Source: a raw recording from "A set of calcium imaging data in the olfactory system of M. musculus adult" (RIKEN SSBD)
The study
Two-photon GCaMP imaging in living adult mice at several levels of the olfactory system (sensory neurons, their axon terminals in glomeruli, mitral/tufted cells), comparing activity during nasal airflow and during odors at several dilutions.

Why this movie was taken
It is one trial of an odor series, not chosen for what it shows, so it may be uneventful. A tracheotomized mouse expresses GCaMP3 (brighter when calcium rises) in olfactory bulb mitral/tufted cells; that these are dendrites in glomeruli is inferred. Odor: triethylamine, 1:100 inferred from the file name. Artificial sniffing, one cycle per 0.6 s (inferred). Stimulus times are not recorded; onset near 55 s is inferred from other sampled trials of the series. Both panels show the same 509 x 509 µm field, 1.99 µm per pixel. Left: fluorescence. Right: dF/F against the mean of 48-53 s; black no change, red to yellow to white increase, blue to cyan decrease. 88 frames, 0.429 s apart, 3-frame running mean, 39.9-77.3 s of an 81 s recording. No motion or bleaching correction; detector offset not subtracted. Single sniffs are not resolved; fast flicker or banding may be aliasing.

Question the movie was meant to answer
Does mitral/tufted cell fluorescence change around the inferred odor time, and if so where, in which direction and for how long?

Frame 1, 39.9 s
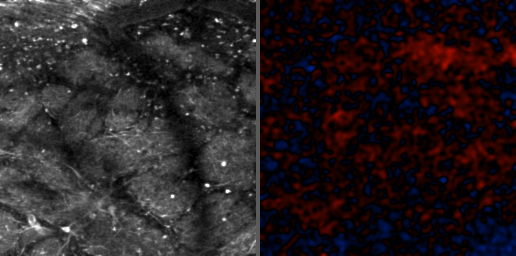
Mitral and tufted cells gather their input here in glomeruli, rounded territories tens of micrometres to about 100 µm across, where their dendritic tufts (inferred to carry the GCaMP3) meet axons of olfactory neurons that share one receptor type. The tufts form finely textured domes separated by darker borders. The dark band running between glomeruli is probably a blood vessel's shadow. Brighter fibres and a few cell bodies, perhaps external tufted cells, lie between glomeruli on the side away from the large surface vessel.

Normally, sensory axons release glutamate and depolarize the tufts, calcium enters, and periglomerular and short-axon cells restrain the output. Each glomerulus can therefore be excited, suppressed or left alone. Because the trachea is bypassed, pumped air replaces breathing, and in other work airflow alone can drive sensory neurons. Triethylamine will test what odor adds; amines are known to engage TAAR receptors, whose glomeruli cluster dorsally, but a 1:100 dilution may recruit others.

About 15 s before the inferred odor, the network is near its resting level. Calcium signal is slightly above the 48-53 s reference in some glomeruli, most clearly a group near the surface vessel. This could be fluctuating airflow-driven or spontaneous activity, or slow bleaching or focus drift; it is not evidence of an odor response.

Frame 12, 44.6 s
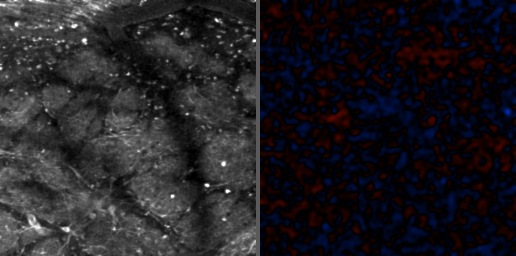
Before the inferred odor, the glomeruli hover around their resting calcium level, and none settles into a sustained rise or fall. The increase in the tufts near the surface vessel had largely gone by 40.8 s, returned weakly at about 41.6 and 42.9 s, faded at 43.8 s and is faintly back now. A fall and partial return within a second or two make slow bleaching, suggested earlier, an unlikely main cause.

These returns come roughly every 1.5 s, the beat expected when calcium locked to a 0.6 s sniff is sampled every 0.43 s. These tufts therefore probably follow each cycle of odor-free airflow, through mechanically sensitive receptor neurons or traces of ambient odor; in other work airflow alone drives receptor axons in about half of glomeruli (PMC13116878). The running mean damps so fast a beat, so the real modulation is probably larger. Other weak patches, including a brief decrease at 43.8 s, cross glomerular borders as loose bands, which line-by-line scanning of that beat or slight tissue movement could produce. One bright cell body between glomeruli dims briefly at 43.8 s, too briefly to distinguish lower calcium from movement. This flicker sets the level an odor response must exceed.

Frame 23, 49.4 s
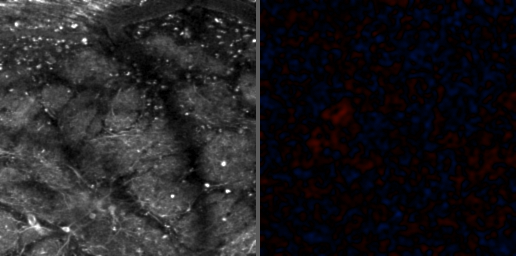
Individual glomeruli now rise and fall separately, still before the inferred odor. At 45.5 s, calcium signal increases across much of one round glomerulus beyond the vessel shadow and in part of another, left of centre. Both largely fade by 46.8 s. The second dips slightly below reference at 47.6 s and is faintly up again at 49.4 s, while other glomeruli take brief turns. Tufts within one glomerulus share receptor input and are coupled, so small bursts of airflow-driven or spontaneous activity could lift them together.

These patches fit single glomeruli, unlike the loose bands seen earlier, which favours neural activity over tissue movement there. The two rises in the glomerulus left of centre are about 4 s apart, too slow for the 1.5 s beat of sampled sniffs, so slow spontaneous bursting is more likely there than a response to every airflow cycle. A bright cell body between glomeruli goes up at 45.5 s and down at 46.8 s, either from activity or from slight movement. The calmer map at 48.5 s falls inside the reference window, so it does not prove the network quieted.

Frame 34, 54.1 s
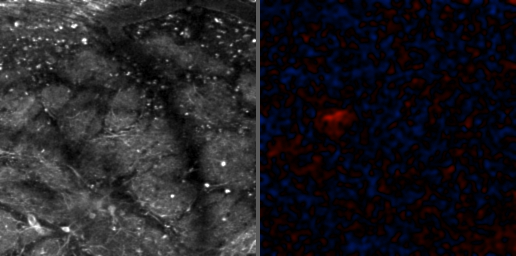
One glomerulus, left of centre, now fires another burst while most of its neighbours stay near or slightly below reference. It is the same one that flickered up at 45.5 and 49.4 s. It is quiet or slightly low until about 52 s, then rises by 53.2 s and is still up at 54.1 s, to about the height of the 45.5 s burst. The increase fills much of one glomerulus and is strongest on the side toward the surface vessel, as expected if tufts sharing one receptor's input depolarize together, some more than others.

This could be the first odor response, since the 55 s onset is only inferred and the running mean smears a rise earlier by about one frame. But its size and its spacing, again about 4 s after the last burst, fit one more spontaneous or airflow-driven event better; persistence will decide. Weak increases in glomeruli farther left are within flicker.

The bright cell body between glomeruli goes up, down and up again (50.2, 51.9, 53.2 s), then returns near reference. Other bright bodies stay steady, and its swings about 3 s apart are slower than the sniff beat, so slow bursting is more likely than aliased sniffs or whole-field movement.

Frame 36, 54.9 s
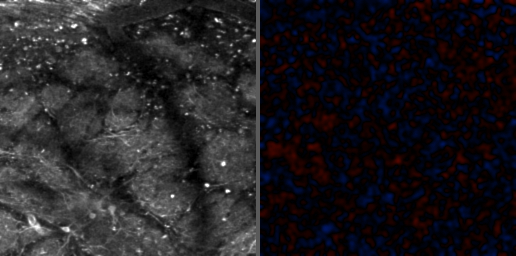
The burst in the glomerulus left of centre is ending. Its calcium signal falls at 54.5 s and is only a faint remnant at 54.9 s, with the part nearest the surface vessel fading last. The tufts are probably no longer being driven, so calcium is pumped out and GCaMP3 releases what it had bound; periglomerular inhibition could help end a burst, but the frames cannot show that. A rise lasting about two seconds, like its earlier bursts, fits spontaneous or airflow-driven activity better than a sustained odor response, though a brief response to an earlier onset is not excluded.

Farther left, on the side away from the surface vessel, a weak increase stays in place through all three frames. It runs across tufts and fibres in a loose band, and neighbouring frames share averaged data, so it could be low-level input, aliasing or slight movement. No widespread odor response is visible yet.

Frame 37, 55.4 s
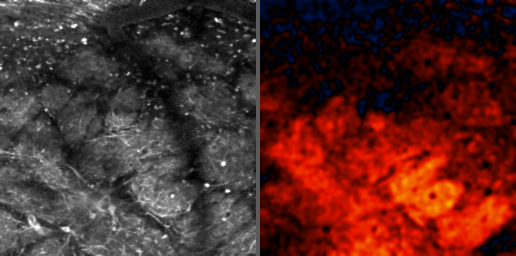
The odor response appears to begin here: many mitral and tufted cell dendrites take up calcium almost together. Receptor neurons are probably releasing glutamate at many glomeruli, with a strong 1:100 stimulus recruiting beyond amine-tuned receptors. The rise is strongest on the side away from the surface vessel, in an inner glomerulus beside the vessel shadow (about 40% above reference) and in its outer neighbour across the foot of that shadow (about 30%). The large round glomerulus beyond the shadow is still weak, near 13%. Fibres and tissue between glomeruli also brighten, from active processes or out-of-focus light.

The map was near reference at 54.9 s, so the rise probably comes mainly from the newest of the three averaged frames and is understated. The glomerulus that burst at 53-54 s rises only moderately, so that burst did not predict this pattern.

A bright body within the strongest glomerulus stays unchanged, which argues against a general illumination change. Tissue near the surface vessel and part of one central glomerulus stay flat or slightly low; inhibition there is possible, but the dip is near flicker level.

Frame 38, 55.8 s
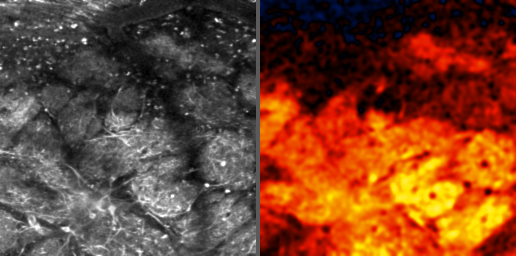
The odor response strengthens and recruits more glomeruli. Receptor input is probably continuing, so calcium builds in the mitral/tufted tufts faster than they clear it. The inner and outer glomeruli that led remain among the strongest, but a sustained step alone would about double the averaged signal here, so their growth need not mean accelerating input.

The large glomerulus beyond the vessel shadow rises more than that, from weak to strong across its tuft; one at the left edge also brightens about fourfold. Tissue farther toward the field's middle rose earlier although it lies on the same scan lines, so scan order does not explain this delay of a few tenths of a second. Less sensitive receptors or slower odor access to their sensory neurons could.

Other glomeruli remain selective: an elongated one near the surface vessel rises moderately, while its rounded neighbour stays weak. Part of one central glomerulus is now near reference instead of slightly low, weakening the suggestion of inhibition there, while thin processes beside it brighten. Bright bodies inside two active glomeruli remain almost unchanged, perhaps because they are unresponsive or already calcium-filled.

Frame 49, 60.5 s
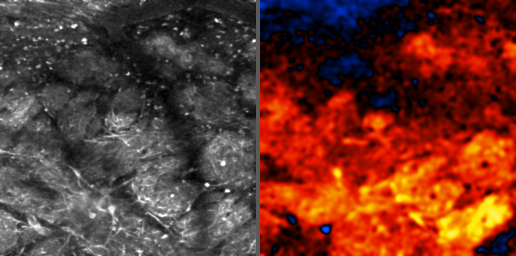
The odor response peaks near 56.7 s, then decays unevenly. Receptor input, external tufted cell bursts and tuft calcium entry probably combine in the peak. By 60.5 s most glomeruli have fallen to between about a third and a half of their peak, the left-edge one furthest. Of the two leaders, the outer one still keeps about 70%, while its inner partner is near 43%; the large glomerulus beyond the vessel shadow is near 38%. Receptor-neuron adaptation and inhibition could each shape such decay, and odor may also have ended. Different rates argue against indicator kinetics alone.

One cell moves the opposite way: the bright cell body between glomeruli that flickered before the odor dims from about 57 s and is now more than 20% below reference, well beyond that flicker. It is probably inhibited, or has lost its own drive, while its neighbours are excited.

Two territories also slip below reference: a glomerulus toward the surface vessel, from about 57 s, and the dark dome of the central glomerulus, from about 58 s. These dips are only about 4-5%. Inhibition or less receptor input could cause them; focus shift or blood absorption could contribute, especially near the dimming strip beside the vessel. Bleaching is less likely because signal was steady before the odor. The central glomerulus's bright base remains raised, so it may belong to a different, excited unit.

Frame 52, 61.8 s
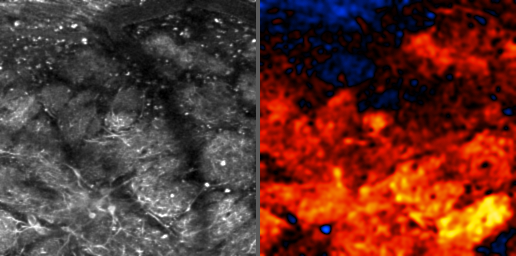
Mitral and tufted cell dendrites remain active more than six seconds after the rise began, but the response is slowly shrinking in most glomeruli. GCaMP3 usually loses most of its signal within about a second once calcium falls, so the persistent signal probably needs continuing receptor input or dendritic depolarization. The outer of the two leading glomeruli remains strongest and falls little. The large glomerulus beyond the vessel shadow declines steadily, while the elongated one near the surface vessel stays moderately raised.

A lower glomerulus at the left edge, far from the surface vessel, goes against the trend: it climbs from about 10% above reference at 58.4 s to about 35% now. Its input may be facilitating, as glutamate input to some glomeruli does over repeated odor inhalations in other work (PMC8059884), or inhibition there may be lifting.

The bright cell body between glomeruli stays about 25% below reference. The two weakly suppressed territories persist and look slightly wider. Widening need not mean stronger inhibition: fading out-of-focus light from active neighbours, or slow drift, would also lower these areas. The weakly raised glomerulus between the elongated and large ones drifts toward reference, with below-reference specks mainly in the adjoining vessel shadow, where dim fluorescence makes the ratio unreliable. No sharp, shared fall marks the odor's end.

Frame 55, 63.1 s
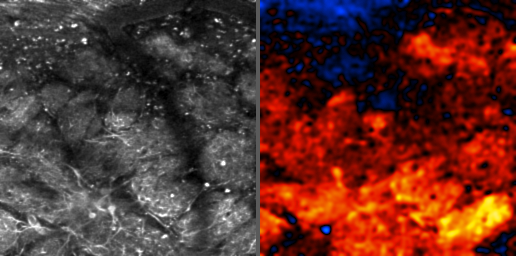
Mitral and tufted cell dendrites mostly keep losing calcium slowly and unevenly, with no synchronous drop to mark the end of the odor. Residual receptor input or lasting dendritic depolarization probably supports what remains. The outer leading glomerulus stays strongest and nearly steady. The large glomerulus beyond the vessel shadow and the fibre-rich tissue beside it weaken slightly, while the elongated glomerulus near the surface vessel holds its moderate rise. These neighbours share one indicator, so their different time courses fit different receptor adaptation or local inhibition, though neither can be separated here.

The lower left-edge glomerulus keeps the level it had climbed to, and the bright cell body between glomeruli remains about 25% below reference, so excitation and suppression both persist this late into the response.

The central glomerulus's dark dome remains a little below reference beside its still-raised base, consistent with sustained inhibition or reduced receptor input. Suppression toward the surface vessel becomes patchier, so the widening noted earlier does not continue uniformly; slow drift or noise could contribute there.

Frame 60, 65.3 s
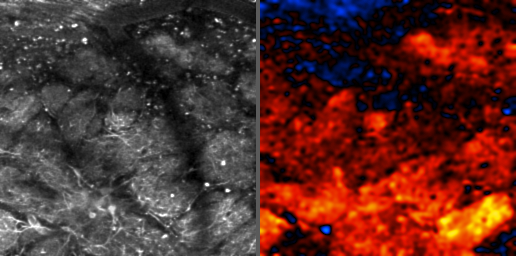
Mitral and tufted cell dendrites continue their slow, uneven loss of calcium, still without a sharp odor-off drop. About ten seconds after the rise began, the outer leading glomerulus declines only slowly, while its inner partner fades further and the large glomerulus beyond the vessel shadow slightly. The elongated glomerulus near the surface vessel holds its level, rippling by a few percent. Similar ripples about 1.5 s apart run through several glomeruli, the beat expected from sampled sniffs, so the tufts are probably still driven by every pumped cycle. Continuing receptor input of this kind would explain why calcium does not clear; lasting dendritic depolarization could add to it.

The lower left-edge glomerulus is at about 40%, close to its highest level so far. The central dome stays a few percent below reference, its small changes no larger than the ripple, and its base changes little. Toward the surface vessel, the below-reference area thins on its vessel side and spreads sideways in a loose band beyond one glomerulus. That shape fits slight tissue or focus drift at least as well as suppression of one receptor's unit, so this area is now weaker evidence for inhibition than the dome. The bright cell body is still clearly suppressed.

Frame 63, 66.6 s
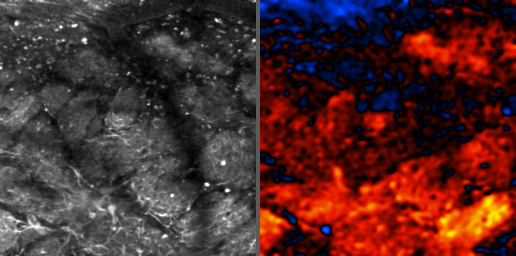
The strongest mitral/tufted tufts stay active more than eleven seconds after the rise began, while a weakly raised strip through the middle of the field slips to or near reference. The outer leading glomerulus is only slightly lower and the elongated one near the surface vessel barely changes, so residual receptor input or lasting depolarization probably still supports them.

The strip starts to darken at 66.1 s and does so mostly at 66.6 s. It includes the weakly raised glomerulus, nearby vessel shadow and part of the fibre-rich tissue beyond it. The weakly raised glomerulus had reached similar low points at 63.5 and 65.3 s, on a slowly falling level, so this dip is probably the latest trough of the sniff beat rather than a new loss of input or onset of inhibition. A band that ignores glomerular borders fits that reading, because scan lines meet the sniff cycle at different phases. The central glomerulus's raised base dips in the same rhythm.

The central dome remains a few percent below reference. The below-reference area toward the surface vessel becomes fainter and patchier, further weakening the case for steady inhibition there. The bright cell body stays suppressed.

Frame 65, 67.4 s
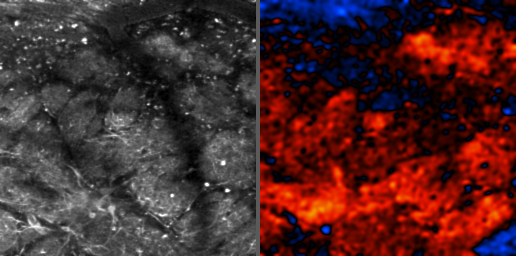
The glomeruli farthest from the surface vessel abruptly lose calcium signal, ending the outer leading glomerulus's slow decline. Its mitral/tufted tufts weaken at 67.0 s, then halve by 67.4 s, while tissue just beyond them goes below reference. The lower left-edge glomerulus, which had stayed near 40%, and the tissue between them also dim. Receptor drive may be dropping, perhaps at odor-off, allowing calcium to clear; suppression could explain the tissue beyond.

Yet the elongated glomerulus near the surface vessel and the large one beyond the vessel shadow hold, and a fibre-rich band closer to the surface vessel brightens. Line-by-line scanning could place a shared late drop only in the last-scanned lines, while aliased sniff signal or movement could create opposite bands. Whether the fall spreads or reverses should separate these.

The middle strip partly recovers, as a sniff beat predicts, so its earlier darkening does not show a lasting loss of input. The central dome and the bright cell body between glomeruli stay below reference.

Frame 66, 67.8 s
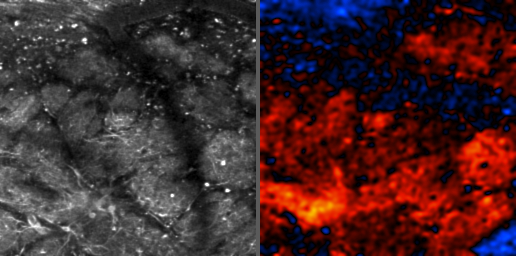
The fall in mitral/tufted calcium now appears near the surface vessel too, but two sites move the other way. The elongated glomerulus, which held at 67.4 s, drops to about half its level across its whole length. The weakly raised glomerulus next to it slips just below reference, together with the vessel shadow. The glomeruli farthest from the surface vessel do not recover. Their tufts are probably losing receptor drive, perhaps because the odor has ended, so calcium is cleared.

A shared drop scanned line by line could produce this order, but the large glomerulus beyond the vessel shadow and the fibre-rich band instead rise for a second successive frame. That suggests new drive or release from restraint there as the odor response ends, although aliased sniff signal is not yet excluded. The bright cell body between glomeruli, suppressed for about ten seconds, also starts to climb back toward reference.

The below-reference strip crosses glomerular borders and had darkened and recovered a second earlier, so it is weak evidence for inhibition. The central dome stays low and its base stays raised.

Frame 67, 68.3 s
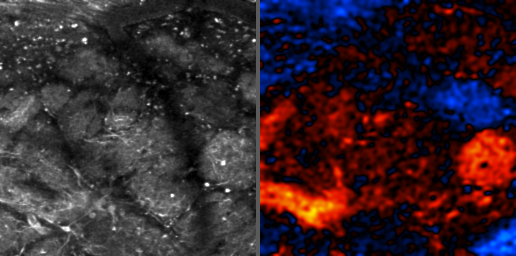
The widespread mitral/tufted response is now collapsing, but a few sites become more active. Calcium signal drops through the middle tissue that was spared at 67.8 s and around the early-leading glomeruli, while the elongated glomerulus falls almost to reference. Receptor drive has probably dropped, perhaps at odor-off. The running mean would stretch even a sudden drop into roughly this course.

The large glomerulus beyond the vessel shadow rises again, from about 18% at 67.0 s to about 31% now, sharply outlined against its fading surroundings, and the fibre-rich band at the opposite edge rises with it. Lingering input alone would not increase calcium, so an off-response is likely: rebound, release from inhibition, or new receptor input as odor leaves. The bright cell body between glomeruli crosses above reference at the same time, as expected if its suppression ended with the odor; off-responding and odor-inhibited cells around glomeruli are known from other work (PMC3578271).

The weakly raised glomerulus between the elongated and large ones drops about 14% below reference across most of its territory. Its shape makes local inhibition, or loss of airflow-driven input, more plausible than the earlier border-crossing strip did, but persistence must confirm it.

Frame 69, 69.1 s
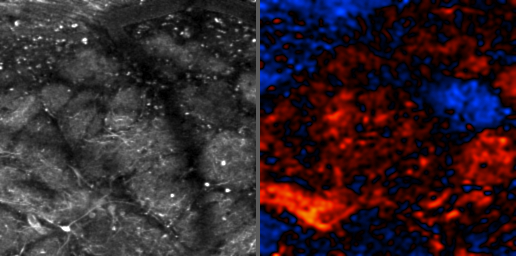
The late rise in the large glomerulus beyond the vessel shadow is ending. Its mitral/tufted signal weakens at 68.7 s, then drops to a moderate level by 69.1 s, most on the side facing the shadow; the drive or rebound behind its off-response is probably brief, leaving calcium to clear. The glomerulus at the left edge also fades almost to reference. The fibre-rich band has lost about a quarter of its late peak but is now the strongest extended site.

The bright cell body between glomeruli swings the other way, to nearly 30% above reference from about 25% below two seconds earlier. So large a reversal at one cell fits release from inhibition followed by rebound better than tissue drift.

The glomerulus between the elongated and large ones stays clearly below reference in every frame. Neighbouring frames share averaged data, but this now fits local inhibition or loss of airflow-driven input better than a passing band.

In contrast, the central dome, long suppressed, now exceeds reference by about 6%, and the elongated glomerulus partly recovers at one end. Inhibition may be lifting as odor drive wanes. These rises are small, and the glomerulus left of centre brightens with them, so returning airflow-driven input remains possible.

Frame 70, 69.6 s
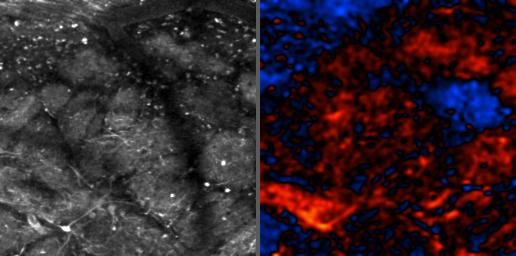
The suppressed glomerulus stays low while its elongated neighbour near the surface vessel becomes active again. Signal in the neighbour's mitral/tufted tufts, almost at reference at 68.3-68.7 s and recovering at one end by 69.1 s, is now raised along most of its length, to about half its level late in the odor response. Its drop therefore did not mark a final loss of drive. Returning airflow-driven input or rebound from inhibition could lift the tufts, though a slow beat from aliased sniffs remains possible.

The glomerulus between the elongated and large ones keeps nearly the same outline and depth. This frame shares no averaged data with 68.3 s, so the decrease is genuinely persistent, probably through less receptor input or through periglomerular or short-axon inhibition. In other work suppressed mitral/tufted calcium nearly always came with suppressed glutamate input (PMC8059884), which favours lost tonic drive. Opposite changes in neighbours make bleaching or a shared focus shift unlikely.

The large glomerulus beyond the vessel shadow weakens further, consistent with calcium clearing as its late drive ends. The fibre-rich band also declines, while the bright cell body at its edge climbs to about a third above reference.

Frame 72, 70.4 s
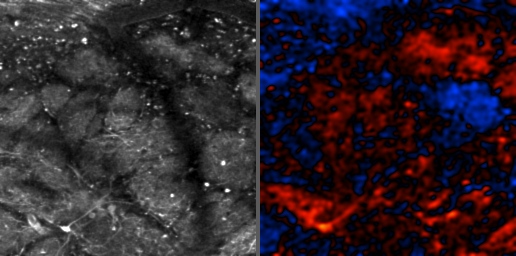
The late-responding glomerulus beyond the vessel shadow has nearly returned to rest: calcium signal in its mitral/tufted tufts thins at 70.0 s and is patchy around reference by 70.4 s. Receptor drive there has probably ended, leaving calcium to be pumped out, although inhibition could also hasten the decline.

Its suppressed neighbour stays just as low within the same outline, while the elongated glomerulus on its other side brightens slightly at 70.0 s and then holds. The decrease now outlasts the large glomerulus's response, so fading light from that active neighbour cannot be its main cause; lasting local inhibition or lost receptor drive fits better.

The fibre-rich band has fallen to about a third of its late peak, leaving the bright cell body between glomeruli and its main process standing out. That cell, perhaps an external tufted cell, was suppressed through the odor and is now about 35% above reference; because its process brightens along its length, activity after release from inhibition is a better explanation than slight movement. The central dome stays weakly raised, supporting release from its earlier, shallower suppression.

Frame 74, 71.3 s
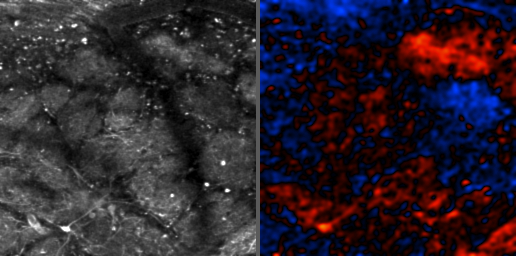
The elongated glomerulus near the surface vessel is gaining activity while most of the odor response fades. Its calcium signal holds through 70.9 s, then climbs across most of its mitral/tufted tufts by 71.3 s. This second rise has now built over nearly three seconds since its low at 68.3-68.7 s, so it is more than slow clearance of odor-evoked calcium. Renewed airflow-driven input, rebound from inhibition or a local burst could drive it; a build-up longer than the 1.5 s sniff beat makes aliasing less likely.

The outer glomerulus that led the odor response, back at reference by 69 s, and the tissue just beyond it also become weakly active again, so the return is not confined to one glomerulus.

The suppressed neighbour keeps nearly its full depth. A weaker decrease now spreads into the large glomerulus itself. Its tufts may be undershooting after their late response, but slow drift could produce so slight a dip.

The fibre-rich band weakens further while the bright cell body at its edge stays about a third above reference. A glomerulus beside the vessel shadow remains only a few percent above reference.

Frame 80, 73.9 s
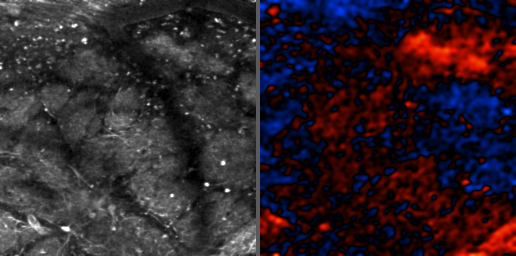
The elongated glomerulus near the surface vessel settles into renewed activity, while suppression of its neighbour slowly eases. Its mitral/tufted tufts stay raised with only small fluctuations, as high as in the later part of the odor response, so calcium entry is probably balancing clearance. With the stated sniff and frame intervals, aliasing should beat about every 1.5 s; a plateau lasting over 2.5 s makes it a poorer explanation than renewed airflow drive, rebound or lasting depolarization, though sniff timing is inferred.

The suppressed glomerulus recovers about half its depth by 73.9 s but remains below reference. Because the elongated one brightens little, scattered light from it is unlikely to explain this; waning inhibition or returning tonic input fits better. The large glomerulus keeps its slight dip, for which slow drift remains possible.

Activity also returns far from the surface vessel: the outer glomerulus is about 10% above reference, and the lower left-edge one, below reference after the collapse, rises to about the same level.

The fibre-rich band largely fades by 72.1 s, including along the bright cell's main process. The cell body stays raised longer, weakening by 73.9 s, perhaps because somatic calcium clears more slowly. The central dome is still slightly above reference.

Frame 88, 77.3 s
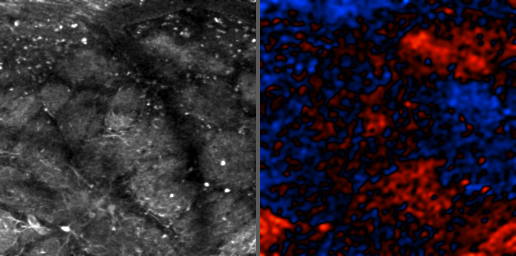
The glomerular network ends the movie altered from its pre-odor state rather than fully at rest. The elongated glomerulus near the surface vessel keeps its second plateau until about 74.5 s, then declines slowly but remains raised, so its airflow drive, rebound or lasting depolarization is probably waning. Its suppressed neighbour stops recovering and is slightly deeper by 77.3 s, so the easing described last time did not continue. Nine seconds of decrease within one outline still fits inhibition or lost tonic input, although slow drift may add to the broader, shallow dip around it.

The clearest new rise is in the lower left-edge glomerulus, which climbs from about 10% to 20% above reference by 77.3 s; the outer glomerulus stays weakly raised. The inner glomerulus beside the vessel shadow is about 8% above reference and edges up to 12% at the end, a residue it has carried since the collapse more than a new event. Tonic or airflow drive may be returning to all three.

The bright cell body between glomeruli and its process weaken by 74.7 s and brighten again around 75-76 s, a further slow burst like those before the odor. The glomerulus left of centre also brightens briefly, much as it did before the odor.

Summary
Mitral and tufted cell dendrites receive receptor-specific input in glomeruli, where glutamate excites them and local interneurons restrain them. Before the inferred odor (39.9-54.9 s), the elongated glomerulus near the surface vessel flickered with the 1.5 s beat expected of sampled sniffs, so airflow probably drove it; another, left of centre, burst about every 4 s. At 55.4 s many glomeruli rose almost together, most strongly in two on the side away from the surface vessel. The response peaked near 56.7 s, then declined at different rates: at 65.3 s the outer leader kept over half its peak, its inner partner about a quarter, while a lower left-edge glomerulus climbed. One bright cell body fell about 25% below reference, and the central dome a few percent below. Different adaptation, input and inhibition probably shaped these courses.

Between 67.4 and 70.4 s most activity collapsed, probably at odor-off. The large glomerulus beyond the vessel shadow and the fibre-rich band first rose again, and the suppressed cell body rebounded above reference. One glomerulus went below reference from 68.3 s, while its elongated neighbour became active again and was still raised at 77.3 s.

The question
Yes, fluorescence changes, and this movie answers the question partly. Place and direction are clear. Increases cover much of the field beyond the surface-vessel side from 55.4 s, and most last 12-15 s (compare 39.9, 55.4, 65.3 and 69.1 s). Decreases are fewer: one cell body and, weakly, the central dome during most of the response, and the glomerulus between the elongated and large ones from 68.3 s to the end (69.1, 77.3 s). Two repeat trials of the same field show a similar pattern, including all three of these decreases; onset varies by about half a second. Attribution is still limited, because stimulus times are missing and there is no blank. The strip beside the surface vessel dims in every trial but by different amounts, and was steady before the odor, so focus or blood changes are likelier than bleaching. The dip in the glomerulus toward that vessel is not clearly repeated. The recording ends before every site returns to reference, so total duration remains open.

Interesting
1. One glomerulus was weakly raised during the response, then fell about 15% below reference and stayed low for nine seconds while neighbours rose or decayed. It does so after the response in both repeat trials too. Lost airflow drive or lasting inhibition could explain it; in other work suppressed mitral/tufted calcium usually came with suppressed glutamate input (PMC8059884). I am confident of the decrease, not of its cause. Trials with airflow on or off, and glutamate imaging there, would test it.

2. The end of the response is an event of its own. The large glomerulus rose from about 18% to 31% as others fell, the suppressed cell body swung from about 25% below to 35% above reference, and the elongated glomerulus returned to its late-odor level. The first two recur in both repeats; the elongated return is weaker in one. Release from inhibition, rebound or restored airflow drive could explain them; confidence in the cause is low. Varying odor duration, and imaging receptor terminals, would help.

3. Neighbouring excited glomeruli followed different time courses: the outer leader declined slowly while its inner partner fell fast. Receptor adaptation or inhibition could differ between them. The difference is clear and repeats, its source unknown. Imaging terminals and tufts together across dilutions, with frames locked to the sniff, could separate these.

